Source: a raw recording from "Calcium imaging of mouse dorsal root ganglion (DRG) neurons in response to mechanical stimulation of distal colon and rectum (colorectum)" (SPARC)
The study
The authors keep ganglia connected to the excised colorectum in warm Krebs solution, stimulate the gut mechanically (distension, mucosal shear) and then chemically, and image which DRG neurons respond and where they lie.

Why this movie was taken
It is one of many recordings across ganglia, mice and stimuli, not chosen for what it shows. It films the L1 ganglion of a 19.5-week female (zymosan group; the record does not explain the grouping). By its file name, the stimulus is fluid flow along the colorectal lining; onset times are not recorded. VGLUT2 sensory neurons express GCaMP6f (brighter when calcium rises). Only a small share of a ganglion's neurons serve the colon. Widefield; top panel: fluorescence as deposited, reduced in size; bottom: the aligned field, each spot's rise over baseline relative to its surroundings (black none, white 4%), lightly smoothed. The bottom panel hides field-wide changes, and movement, focus shifts or debris can light it up; rings or crescents appearing with shifts are probably dust. 175 frames over about 35 s (about 0.2 s apart, timing inferred from this mouse's other recordings); one frame in 12 was kept, so brief events can be missed. Scale unknown.

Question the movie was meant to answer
Do any neurons in this ganglion change their calcium signal during mucosal shear, and if so, which ones and when?

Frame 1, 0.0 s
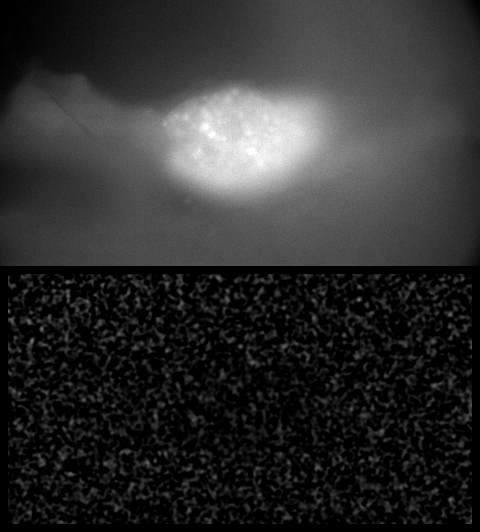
The L1 ganglion holds the cell bodies of sensory neurons, each with one axon that splits toward a peripheral target and the spinal cord. A few of these neurons probably reach the colorectum, since L1 contributes to its lumbar splanchnic supply in mice. Flow along the lining should deform mechanosensitive endings there. If they fire, spikes travel up the nerve and can invade the soma, where voltage-gated calcium channels open and GCaMP6f brightens. In other preparations this signal rises within a fraction of a second and decays more slowly, so the soma acts as a remote readout of events in the gut wall. The experiment asks which few cells, if any, detect shear.

For now the ganglion appears to be at rest. Somata are resolved as packed round spots along its upper and central part, while the rest blurs into out-of-focus glow, so activity in deeper cells could be missed. A few somata stand out, but one frame cannot tell high resting calcium from more sensor or better focus. The change map shows only fine noise, with no soma-sized rise over the ganglion. No neuron is detectably responding yet, although a steadily active cell would be hidden in its own baseline.

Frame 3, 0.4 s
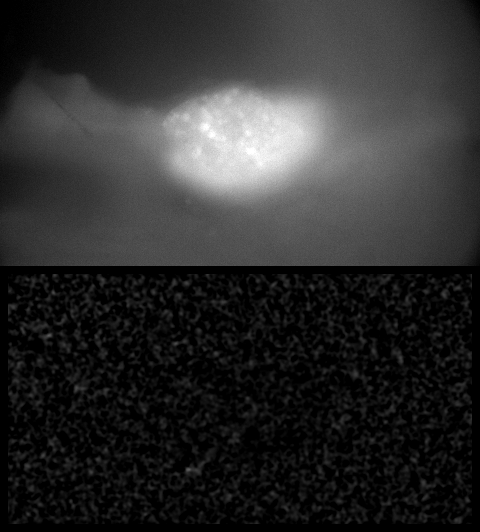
The ganglion's neurons remain at their resting calcium level: the somata that stood out at the start keep the same relative brightness, and no soma-sized rise appears among them. The only local change that builds up is a weak patch with a faint streak running from it along the lower border of the ganglion. It lies just outside the packed somata, over a dim speck in the surrounding tissue, so it is probably debris or a slight shift of the ganglion's edge rather than a neuron firing.

Less than half a second of silence says little about shear sensitivity. The flow may not have started, and even if it had, the fluid must first deform the endings and enough spikes must reach the soma to lift GCaMP6f above noise. A single spike could also fall below what widefield detects against this much out-of-focus glow.

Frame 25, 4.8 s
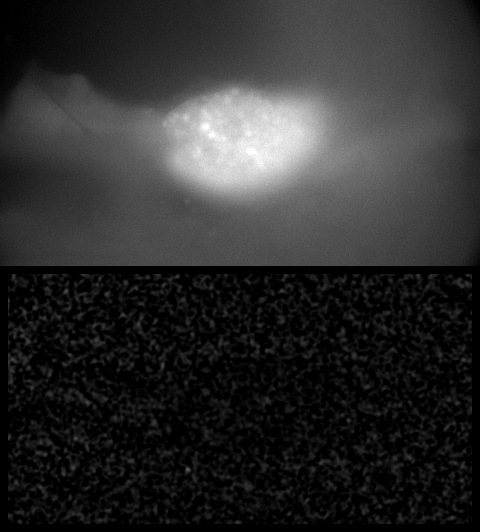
One neuron in the centre of the ganglion, beside its bright somata, probably fires briefly; the other resolved cells stay at resting calcium. Its compact, soma-sized rise is absent at 1.2 s, jumps to nearly 2% at 1.4 s, and fades in place to near baseline by about 2.6 s, with a decay time of roughly a second. An abrupt rise and slower, graded fall are what a short run of spikes should produce as calcium enters and is then cleared. A small patch with a dark hollow flashes just below it over the first few of those frames, so slight movement contributes nearby, but the cell's glow outlasts it. The same soma gives stronger compact rises, of about 3%, in three other recordings of this ganglion under flow or distension, which favours a real neuron over displacement.

The speck below the ganglion fades and returns without leaving its place, and faint lines appear at 1.2 s along the dark hairline beside the ganglion. Both fit small movements of the preparation, supporting the earlier reading of debris. After 2.6 s no neuron holds a rise. Without an onset time, this event could be an early response, a reaction to a tug or spontaneous firing.

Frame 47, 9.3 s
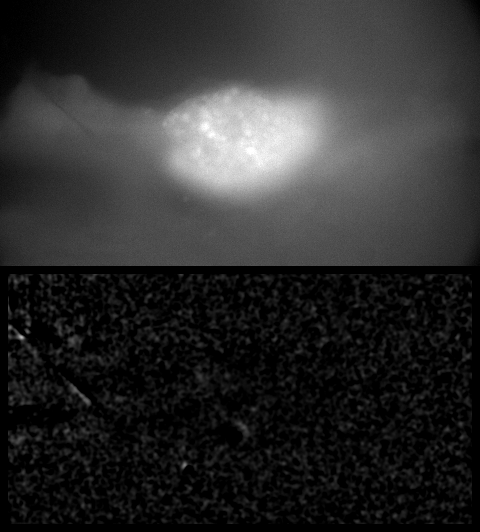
The ganglion's neurons show no convincing calcium response as the preparation itself begins to move, and the central neuron that fired at 1.4 s stays near baseline. Until 7.8 s the somata are at rest. By 8.4 s an elongated patch brightens in the blurred lower centre of the ganglion, and by 9.3 s it has become a weak crescent beside a dark hollow. A firing soma should brighten as a compact spot and then fade in place, so this change of form fits dust or shifting tissue better than calcium entry. From about 8.9 s a faint, blurred rise also starts near the brightest soma, too weak and too close to the movement to interpret.

The speck below the ganglion flashes at 8.4 s, and the hairline in the neighbouring tissue gains a bright edge by 9.3 s, having shifted slightly. Neither is a soma. In a second shear recording of this ganglion, movement gathers at nearly the same time, and the lower patch shifts there too, whereas two distension recordings lack that patch movement. Fluid starting to flow in the gut and tugging the attached nerve is therefore a likely cause, though still an inference. In that second recording the central neuron turned on at about 7.8 s; here it does not.

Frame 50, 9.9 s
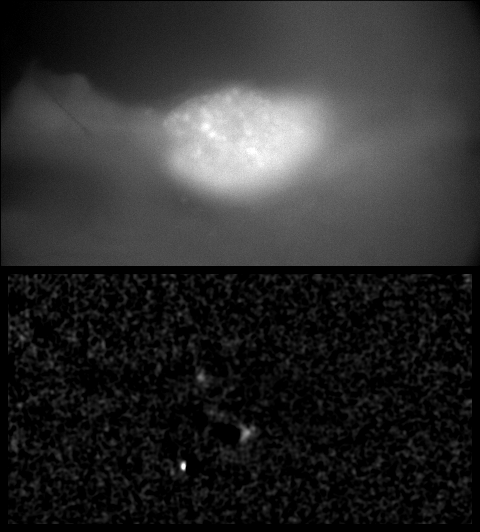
One neuron may now be starting to respond, although the spot is blurrier than a firing soma in focus should be: a rise builds among the resolved cells near the brightest soma. It has been climbing since about 8.9 s and reaches nearly 2% by 9.9 s, staying in place. Its core is soma-sized, but a faint skirt spreads about a cell further out, and the upper border of the ganglion brightens with it. A deep cell glowing through the cells above it would look like this as calcium entered during a run of spikes; so would tissue shifting or refocusing.

The preparation is moving. The speck below the ganglion jumps to full strength by 9.5 s, and the crescent grows with its dark hollow, a pair best explained by dust displaced against the bright tissue. The hairline edge, however, fades by 9.9 s while the candidate stays raised, which argues mildly against simple sliding. The somata around it lose some contrast as it brightens, which argues for a focus change, although a deep glow could wash them out too. A link to shear remains a guess.

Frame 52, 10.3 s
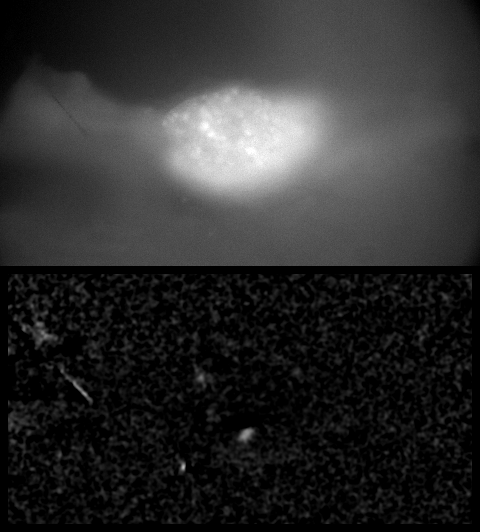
The candidate neuron beside the brightest soma keeps a small rise for another 0.4 s without recruiting neighbours. Its spot stays in place, slightly fainter and more diffuse by 10.3 s. A brief run of spikes followed by slow calcium clearance would fit, but a fall this small is within the noise and does not establish decay.

The preparation moves again, so the settled period needed to test this has not come. The hairline edge returns at 10.1 s and strengthens by 10.3 s with a patch in the adjoining tissue, while the speck below the ganglion weakens. The candidate follows neither change, which mildly favours calcium over simple displacement.

The crescent in the lower ganglion contracts into a compact, soma-like oval, but its dark hollow moves from beside it to above it. A neuron's calcium rise would not produce a travelling hollow, so shifting dust or tissue remains likelier, although a response there could be hidden.

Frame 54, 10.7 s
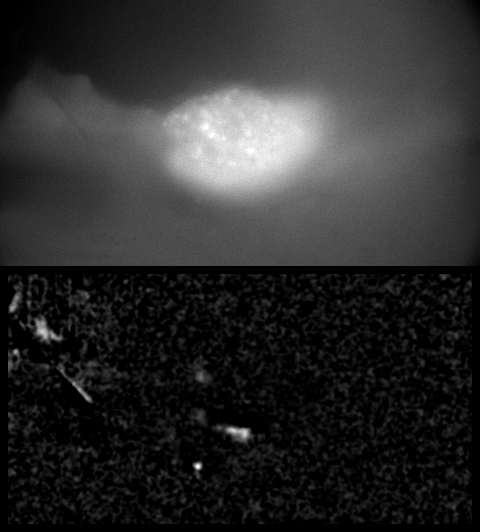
The candidate neuron near the brightest soma holds its small rise, which has now lasted about 1.8 s. It stays in place, though broader and less sharply defined at 10.7 s, with no further build-up or clear decay. That fits continued weak firing or residual calcium in a deep cell, but a slight focus change could do the same.

The surrounding tissue is now visibly sliding past the ganglion. The speck below it, which I earlier described as fixed, jumps sideways by 10.5 s, and the neighbouring tissue shifts while its hairline blurs. The somata barely move, so the nearby tissue is deforming, perhaps pulled through its attachments. The lower patch stretches into a streak under its dark hollow, further evidence against a firing soma.

A second faint, soma-sized rise appears at 10.7 s over resolved cells below the candidate. One frame during movement is not yet recruitment.

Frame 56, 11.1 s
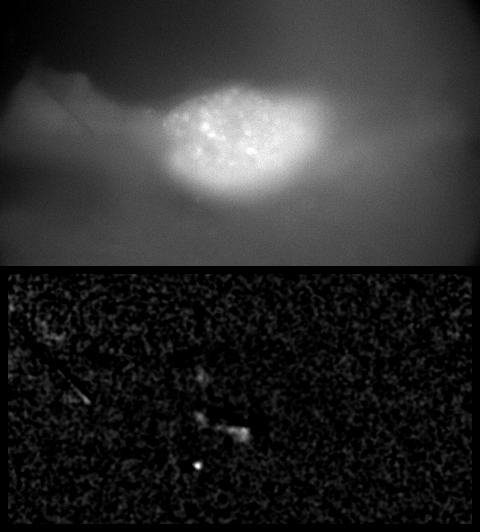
No second neuron can be said to join the first, because the new spot behaves like shifting tissue. The faint rise over the resolved cells below the candidate becomes compact, reaches about 3% at 10.9 s and persists at 11.1 s. Calcium entry during a few spikes could build this way, but the same site had dimmed by about 2% below baseline between 9.5 and 10.3 s, just before it brightened. Firing should not darken a resting soma first; the rim of something sliding to and fro over it would. The spot also borders the dark hollow and nearly meets the streak beneath it.

The first candidate keeps its weak rise in place, now for about 2.2 s, and does not follow these swings. Meanwhile the neighbouring tissue partly settles: its bright patch largely fades by 11.1 s and the hairline edge weakens. The first rise outlasting that change argues against simple sliding, but not against a lasting change of focus. The speck below the ganglion is still bright in its displaced position, so the preparation has not fully returned. Neither site yet establishes a shear response.

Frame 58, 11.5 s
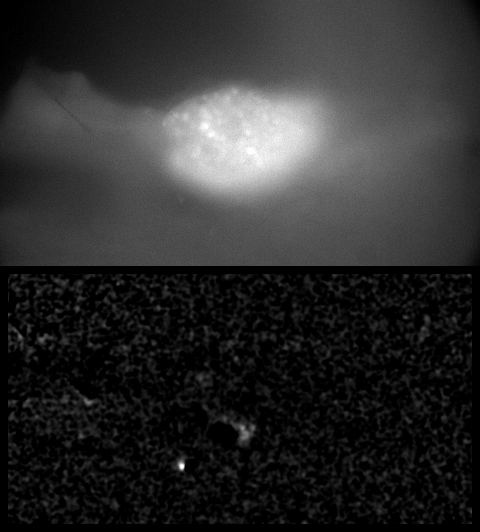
The second candidate site shows tissue movement rather than a neuron's calcium. Its rise vanishes within 0.2 s, between 11.1 and 11.3 s, and by 11.5 s it is more than 2% darker than at rest, too fast and too far down for calcium clearance. By 11.5 s a dark hollow lies where the streak had been, now on the other side of the remaining bright patch. The speck below the ganglion slides the opposite way from its last jump, so the preparation is probably rocking back rather than drifting.

The first candidate stays in place but weakens to about 1% by 11.5 s, some 2.6 s after its rise began. Calcium clearance after a few spikes could produce that fade, yet the tissue's return could too, since both happen together. One end of the lower streak persists near its former position, compact at 11.3 s and rim-shaped at 11.5 s. A response beneath it cannot be excluded, but no neuron yet shows convincing shear-evoked firing.

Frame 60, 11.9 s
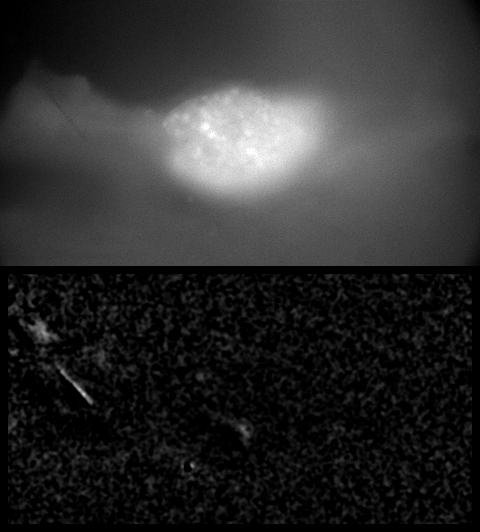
The first candidate neuron still carries a trace of its rise, but no new neuron responds, and most of the change comes from the preparation moving. At 11.7 s the ganglion is almost unchanged. By 11.9 s the dark hollow collapses and the patch beside it shrinks to a faint remnant, just as the speck below jumps to a new position. Such coordinated loss within about 0.2 s is faster than ordinary GCaMP6f decay here and supports displacement as the source of most of the lower signal; the remnant could still hide a weak response.

The neighbouring tissue moves differently: its hairline leaves its resting track, exposing brighter tissue there. The tissue is therefore deforming, not simply rocking back as a unit.

The candidate near the brightest soma survives this change as a small, fixed spot, about 3 s after its rise began. That mildly favours slow calcium clearance, but the spot is faint, and the lower somata look slightly softer, so focus may have changed too.

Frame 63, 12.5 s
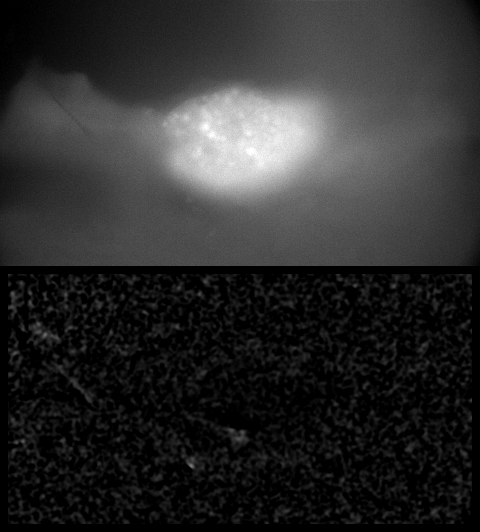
The first candidate neuron loses its small rise and no other neuron responds, so the visible ganglion ends this interval near rest. Its compact spot beside the brightest soma is still present at 12.1 s, faint at 12.3 s and indistinguishable from noise by 12.5 s, about 3 s after it became clear. Calcium cleared after a few spikes could finally sink below detection in this way.

The timing is awkward, however: the neighbouring tissue relaxes over the same 0.4 s, with its bright patch and hairline edge strong at 12.1 s and mostly gone by 12.5 s. My earlier view that the spot's persistence favoured calcium is therefore weaker, because a small shift or refocusing of a bright cell could explain the loss.

The lower patch nearly disappears at 12.1 s, then returns by 12.3 s beneath a re-formed dark hollow. That paired return again points to displacement rather than renewed firing. No response can yet be tied to shear.

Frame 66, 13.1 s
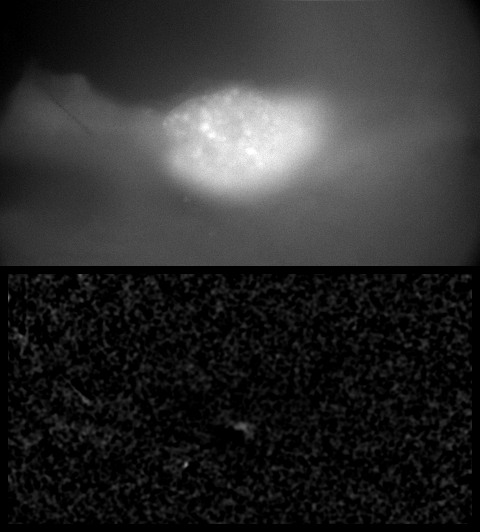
The ganglion's neurons stay near rest: the first candidate's rise does not return, and no other resolved soma shows a lasting increase. The absence is mildly informative because the tissue passes close to its baseline position at 12.7 s, where the hairline edge and the speck below the ganglion almost vanish, then moves again by 12.9 s with both signals back and the speck displaced. Renewed movement therefore does not automatically recreate the candidate's spot, which slightly restores the calcium explanation. The tissue need not have taken the same position or focus as before, though, so a brief burst of spikes remains a guess.

The lower patch persists, but its dark hollow moves from above it at 12.5 s to beneath and beside it by 13.1 s. Calcium entering a fixed soma would not reverse such a pair, whereas dust or tissue displaced in the other direction could. There is still no convincing shear response, and a weak one under that patch would be hidden.

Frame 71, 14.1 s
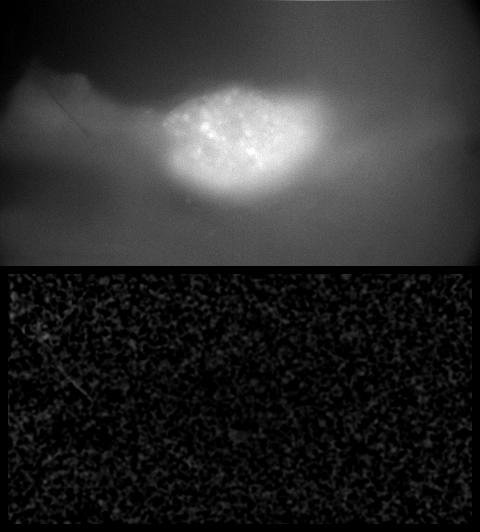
The ganglion's neurons stay at rest while the preparation swings back through its baseline position. The lower patch and its dark hollow fade together from 13.3 s and are almost gone by 13.7 s, leaving no soma-sized rise in their place. That eases my earlier worry that the patch was hiding a response: a neuron firing steadily there should have stayed bright, though a weak or brief one could still be missed. By 14.1 s a faint patch returns with the hollow above it again, the reverse of 13.1 s, as expected if tissue or dust passes through its resting place and out the other side.

The neighbouring tissue moves on its own schedule, its hairline edge vanishing at 13.3 s and returning from 13.7 s. This back-and-forth could come from pulsing fluid or gut movement pulling on the nerve, but neither can be seen. The first candidate stays silent throughout, so no shear response is evident.

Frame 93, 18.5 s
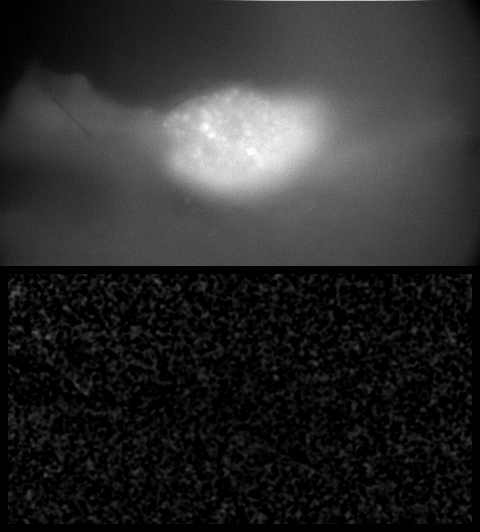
The ganglion's neurons remain at resting calcium through these four seconds, and the preparation moves less than before. The first candidate near the brightest soma stays silent, as does the central neuron that fired at 1.4 s, and no resolved soma holds a rise from one sampled frame to the next.

The lower centre of the ganglion repeats the displaced patch in weaker form. A streak with a dark hollow below it forms there by 15.9 s, shrinks to a small spot by 16.3 s, spreads into a faint patch by 17.1 s and is lost in noise by 17.7 s. Bright and dark partners in the old place mean tissue or dust shifting again rather than spikes in one soma. The speck below the ganglion also reappears at 15.5 to 16.3 s, and the hairline edge comes and goes.

If the earlier surge of movement marked the start of flow, that flow is not driving sustained firing in any neuron resolved here. That would fit L1 sending few axons to the distal colon, but insensitive endings, brief spiking or a stimulus not yet started would look the same.

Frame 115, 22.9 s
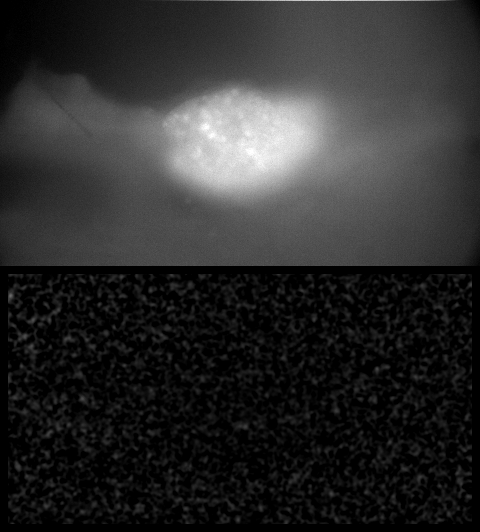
The candidate neuron near the brightest soma repeats its faint, blurred rise, but its cause is still unsettled. It reaches about 1% at 18.7 s, is present at 19.3 and 19.9 s and has gone by 20.7 s. It returns with the displaced patch in the lower ganglion, as it did about ten seconds earlier, so a slight repeat of the same shift or refocus could brighten the spot. It also fades while the patch is still growing, so the two are not locked together. The same site brightens in other recordings of this ganglion, including distension ones, with surrounding somata losing contrast each time. That fits tissue pressed out of focus by the gut's movement, or a deep neuron answering a repeated tug.

The lower patch stretches into a crescent at 19.9 s, contracts above a dark hollow at 20.7 s and is nearly lost by 22.1 s, unlike calcium in a fixed soma. The neighbouring hairline edge peaks later, at 21.5 s.

From about 19.9 to 21.5 s another soma, on the side away from the hairline tissue, carries a marginal rise of about 0.5%. A few spikes are possible, but it coincides with movement. By 22.9 s the resolved neurons are at rest, with no sustained shear response.

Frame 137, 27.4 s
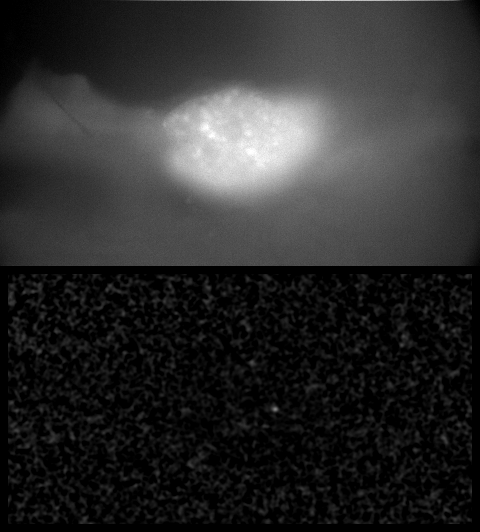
One neuron now gives the most convincing calcium response so far, on the side of the ganglion away from the hairline tissue, where focus begins to blur. Its compact, soma-sized rise is only hinted at from 24.5 s, clear at 25.1 s, strongest from 25.5 to 26.8 s at about 2.5%, and down to about half that but still in place at 27.4 s. A climb within about a second, a plateau of more than a second and then a decline fit a short run of spikes opening somatic calcium channels, followed by calcium clearance. This is neither the blurred candidate near the brightest soma nor the central neuron that fired at 1.4 s; both stay silent.

Movement explains it poorly: the spot has no dark partner and stays fixed. The lower patch reappears only weakly at 27.0 s, well after the rise, and the hairline edge flickers on its own schedule.

A second, fainter neuron near the ganglion's upper border joins from about 25.5 s, a few tenths of a second later, and holds about 1%. The same soma gives brief compact rises in another recording of this ganglion, so it is probably a real cell rather than an edge artefact. Shared input is possible. Shear could be the trigger, as could spontaneous firing or a tug on the nerve; without an onset time, the movie cannot say.

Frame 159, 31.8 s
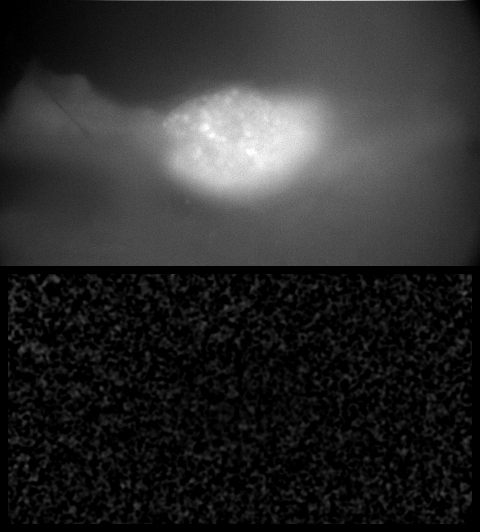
The neuron with the convincing calcium response returns to baseline, completing a single transient. Its soma-sized rise fades in place, weaker at 28.2 s than at 27.4 s and lost in noise by 28.8 s, about 2 s after its strongest frames. The graded fall, with a decay time of about 1.5 s, fits a short run of spikes, after which pumps and buffers probably clear calcium from the soma. Ongoing firing should have kept it bright.

The fainter neuron near the upper border outlasts it. That cell is still raised at 28.2 s, sinks to baseline by 28.8 s and brightens once more at 29.2 to 29.4 s before falling silent. The extra pulse comes after the main cell has returned to rest, so the two overlap but do not follow one identical time course. A streak returns in the lower ganglion from about 28.4 s and the speck below it shows at 28.2 and 28.8 s, so renewed movement may have disturbed this weak signal, but it stays compact and in place.

From 29.6 s no resolved neuron holds a clear rise, and by 31.8 s all are at rest. If flow is continuing, the main cell is either adapting or was never driven by it; without an onset time these cannot be separated.

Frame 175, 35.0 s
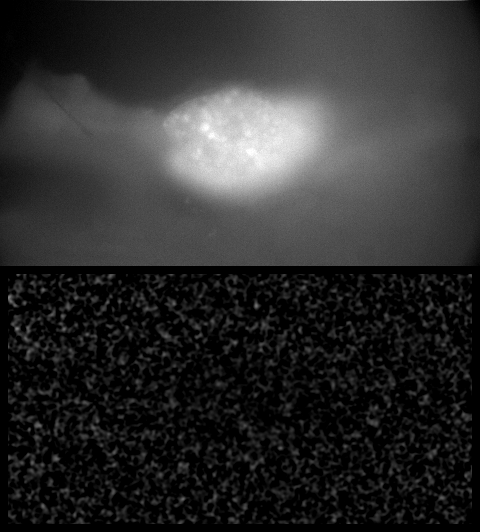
The ganglion's neurons stay at resting calcium to the end of the recording. No resolved soma holds a rise: the neuron that fired earlier, its neighbour near the upper border and the central cell all stay silent. The preparation is also quiet: the displaced lower patch stays absent, and only a faint trace appears along the hairline at about 34.0 to 34.4 s. The stronger speckle at 35.0 s covers tissue and empty surroundings alike, so it is imaging or processing noise rather than activity.

With little movement to hide a response, this silence is good evidence against sustained firing in the in-focus cells, though not against a few spikes or activity in blurred ones. Over the whole movie, three neurons give plausible calcium signals: a brief one in the centre at 1.4 s, a clear transient from about 25 to 28 s, and a weaker one near the upper border from about 25.5 to 29.4 s. None begins with the strong movement at 8 to 13 s, which probably marks fluid moving in the gut. They could be shear responses, spontaneous firing or reactions to a tug on the nerve; without an onset time, the movie cannot decide.

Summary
L1 sensory neurons have their cell bodies in the ganglion and send axons to peripheral targets, a few of them to the distal colon (PMC11263295). If flow excites endings there, spikes can travel to the soma, open calcium channels and brighten GCaMP6f. For most of the 35 s, the resolved somata stay at resting calcium.

A neuron in the centre of the ganglion brightens abruptly by nearly 2% at 1.4 s and fades by about 2.6 s. From about 8.4 to 14.1 s, and more weakly around 16 s and 19 to 22 s, the preparation moves: neighbouring tissue slides, and a patch paired with a dark hollow shifts and reverses in the lower ganglion. A blurred rise near the brightest soma (8.9 to 12.3 s, again 18.7 to about 20 s) accompanies both main bouts; refocused tissue or a deep neuron could cause it.

A different neuron, on the side away from the hairline tissue, rises by 25.1 s, holds about 2.5% from 25.5 to 26.8 s and is back at baseline by 28.8 s, as expected from a short run of spikes followed by calcium clearance. A fainter cell near the upper border is raised from about 25.5 to 28.4 s and briefly at 29.2 to 29.4 s. No resolved neuron then sustains a rise to 35.0 s.

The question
The movie answers this partly. One neuron very probably changes its calcium, from about 25 to 28.4 s: its spot is compact and fixed, rises within about a second, fades more slowly and has no dark partner. Two others probably do: the central cell at 1.4 s and the upper-border cell from 25.5 s. Both are small here, but the same somata give stronger compact rises in other recordings of this ganglion. The blurred spot near the brightest soma, seen at 9.9 s and as a trace at 11.9 s, is undecided and should not be counted as a responder. The quiet frames at 18.5 and 35.0 s argue against sustained firing in focused cells, but not against brief or deep activity.

The movement probably marks the flow, because a second shear recording of this ganglion shows it at nearly the same time and two distension recordings lack it. No clear transient starts with it, so none can be tied to flow onset. Without a recorded onset time or repeats of the same pattern, neither the transients nor the silence can be linked to shear.

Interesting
1. The central neuron is silent through the movement bout here, yet in the second shear recording it jumps to about 3% at 7.8 s, and it is also active in both distension recordings. It could be a mechanosensitive afferent that flow excites inconsistently, or a spontaneously active cell. Colorectal afferents answering both stimuli exist in lumbosacral ganglia (PMC6513768). I am fairly confident of the cell, not of its class. Repeated, time-stamped flow steps, with and without cutting the nerve to the gut, would test this.

2. The upper-border cell starts within about half a second of the clearest responder but has its own later pulse. The two could share an input, or interact through satellite glia, whose gap-junction coupling rises after colonic inflammation in mice (PMC4602093). Confidence is low: this is one coincidence, and the clearest responder shows no comparable transient in the three other recordings. Faster confocal imaging over repeated trials, then gap-junction block, could test it.

3. The tissue movement recurs about ten seconds after the first bout, more weakly. Fluid entering the gut or a colonic contraction may tug the nerve and could itself excite neurons. The blurred spot brightens with such bouts and in distension too, while nearby somata lose contrast, so it may report tissue pressing out of focus or a deep afferent. I am confident of the movement, less of its source. Filming the gut and logging pressure simultaneously, then relaxing its muscle with nifedipine, would help; a calcium-insensitive fluorophore would separate motion from firing.

